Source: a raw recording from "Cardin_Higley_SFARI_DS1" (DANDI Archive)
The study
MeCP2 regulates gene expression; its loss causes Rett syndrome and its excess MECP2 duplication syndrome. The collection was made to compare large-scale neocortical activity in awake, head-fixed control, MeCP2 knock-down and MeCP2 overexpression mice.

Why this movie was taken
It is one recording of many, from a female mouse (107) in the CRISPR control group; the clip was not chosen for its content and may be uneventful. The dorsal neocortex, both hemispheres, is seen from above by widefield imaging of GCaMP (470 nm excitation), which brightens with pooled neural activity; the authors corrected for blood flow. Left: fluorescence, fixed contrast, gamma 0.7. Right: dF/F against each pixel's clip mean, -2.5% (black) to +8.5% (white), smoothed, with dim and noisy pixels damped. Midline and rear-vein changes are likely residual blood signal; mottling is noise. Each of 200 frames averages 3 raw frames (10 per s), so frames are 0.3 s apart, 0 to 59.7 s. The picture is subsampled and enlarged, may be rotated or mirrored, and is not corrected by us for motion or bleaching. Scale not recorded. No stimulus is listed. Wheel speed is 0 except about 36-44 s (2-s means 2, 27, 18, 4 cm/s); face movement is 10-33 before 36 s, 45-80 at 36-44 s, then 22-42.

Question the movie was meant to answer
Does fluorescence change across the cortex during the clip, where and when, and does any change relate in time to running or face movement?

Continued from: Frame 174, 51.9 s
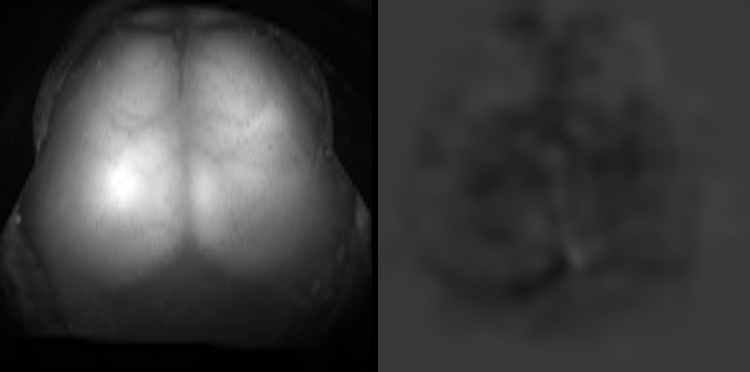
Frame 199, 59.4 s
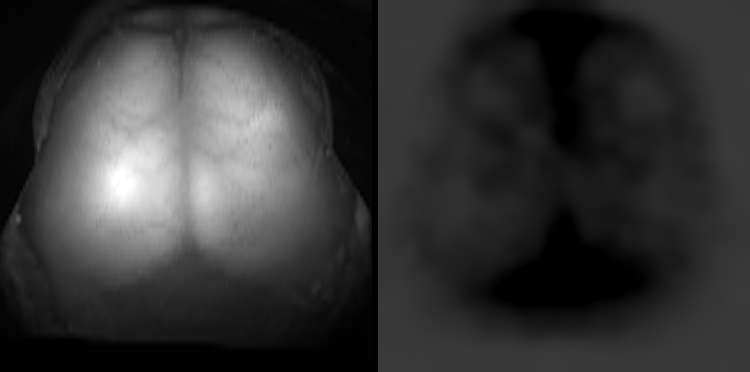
The cortex stays in quiet, shared fluctuation to the end of this stretch, with no second activation like the one at movement onset. It sinks to 1-1.5% below the clip average at 52.2-52.5 s and partly recovers by 53.1 s. Frontal-lateral areas reach slightly above average at 54.3 s while limb cortex stays about 0.5% low. Central and posterior cortex falls again from 55.8 s to about 1.5% below at 56.1-56.7 s, frontal-lateral cortex less so. Both hemispheres recover to within about 0.5% of average at 57.0 and 58.2 s, then fall to about 1-1.6% below by 59.4 s. Firing probably waxes and wanes through shared thalamic or arousal-related drive, as the wheel stays still and face movement declines from 42 toward 22; no specific face movement can be matched to these swings.

The rear sinus and frontal midline darken from 52.5 s, only partly lighten at the rear around 53.4-54.3 s, and stay strongly dark from about 55.5 s even when the cortex recovers. This slow venous change is largely separate from the cortical swings and is probably residual blood signal after the run. Both sinuses darken and widen further at 59.4 s, along with the frontal rim, so the final drop cannot be credited to reduced firing alone.

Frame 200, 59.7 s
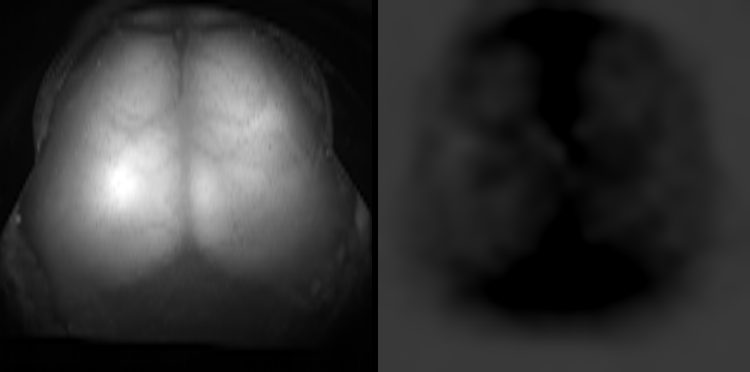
The cortex ends the clip still sinking into a shared low. Most areas in both hemispheres slip slightly further, to about 1.2-2% below the clip average, with medial cortex and central somatosensory territory lowest and lateral cortex of one hemisphere a little higher. Firing may be falling together as in earlier resting lows, but the strongest change is venous: the dark rear sinus signal spreads forward along the midline over 0.3 s, nearly meeting the dark frontal midline. Residual blood signal therefore probably accounts for much of the medial drop, and retrosplenial activity cannot be judged here. The wheel is still, so running does not explain it directly, though a slow vascular recovery after the run could.

Across the clip, the clearest neural event remains the bilateral limb-area burst near movement onset, peaking at 37.2 s, which faded before running ended. This single control recording shows no comparable activation at rest and cannot by itself reveal an effect of MeCP2.

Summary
The dorsal neocortex contains linked motor, sensory and association areas whose pooled calcium signals GCaMP reports. In other work, thalamic, corticocortical and neuromodulatory inputs coordinate these areas, and movement adds motor commands and body feedback.

From 0 to about 36 s, the resting mouse's cortex fluctuated by roughly 1-2% in both hemispheres, including a brief near-global pulse at 9.6 s. Frontal-lateral and posterior-medial areas sometimes moved in opposition, with an apparent front-to-back sweep at 31.2-33.0 s. After a low at 34.5 s, the cortex recovered and activated broadly by 36.6 s. Paired areas, probably limb and trunk somatosensory with adjoining motor cortex, led this rise and passed 8.5% at 37.2 s. They fell to about 5-6% by 37.8 s and 2.6% by 39.3 s, with a rebound to 3% at 42.0 s. Frontal cortex rose to 2-3% at 43.5-43.8 s as the mouse slowed. Limb cortex then stayed 1-2% low from 45.0 to 47.1 s, recovered by 48.0 s, and small fluctuations resumed. The final low at 59.7 s is dominated medially by dark venous signal, so it is weak evidence for reduced firing.

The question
Partly answered. Fluorescence changed across both hemispheres, most strongly at 36.6-37.8 s, when activation coincided with increased face movement and the start of slow wheel motion. The paired limb-area patches at 36.9 s support cortical activity; 37.2 s shows the peak, and 39.3-40.5 s shows decline despite fast running. The frontal rise at 43.5 s fell in the 2 s with most face movement. At rest, limb, visual and retrosplenial levels were only loosely related to face movement (correlation about 0.5 over eighteen 2-s means, weaker without 8-10 s), and frontal-lateral cortex showed no relation.

The 2-s means cannot establish which came first, and running and face movement rose together at onset, so their contributions cannot be separated. Residual blood signal makes midline and posterior amplitudes uncertain; sideways brain shifts were too small to explain the large sinus changes. One bout in one control mouse says nothing about MeCP2's effect.

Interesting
1. The limb-area burst peaked at 37.2 s, before the fastest running, then faded. It could signal movement initiation or postural adjustment, followed by adaptation or inhibition. Abrupt rises that include limb cortex also occur at run onsets in another recording of this mouse and in a second control mouse, where limb signal sometimes stayed high through the run, so the fading is not fixed. In other work, a widespread rise at spontaneous walking onset also shrinks in steady walk (PMC10120783). I am fairly confident of the timing, less of the cause. Many bouts aligned to limb video, plus electrical recordings, would test this.

2. Frontal-lateral and posterior-medial cortex alternated at rest (13.2-15.6 s), and activity seemed to sweep backward at 31.2-33.0 s, with posterior areas 0.3-0.6 s later. This could reflect loosely coupled networks or a travelling wave. Confidence is low to moderate: the changes are small, the two territories were still weakly positively correlated overall, and no consistent lag appeared across the rest of the resting period. Lagged correlations in longer recordings, compared with a calcium-independent GCaMP channel, would help; silencing frontal cortex could test whether it drives the sweep.

3. Limb areas stayed low for over 2 s after the run (45.0-47.1 s), longer than any resting low, while frontal cortex was near average. Lost feedback or lingering inhibition could explain this, as could delayed blood signal. The second control mouse shows similar lows after several stops, so the pattern recurs, but its cause stays uncertain. Repeated stops, interneuron imaging and independent blood measurements would distinguish these.

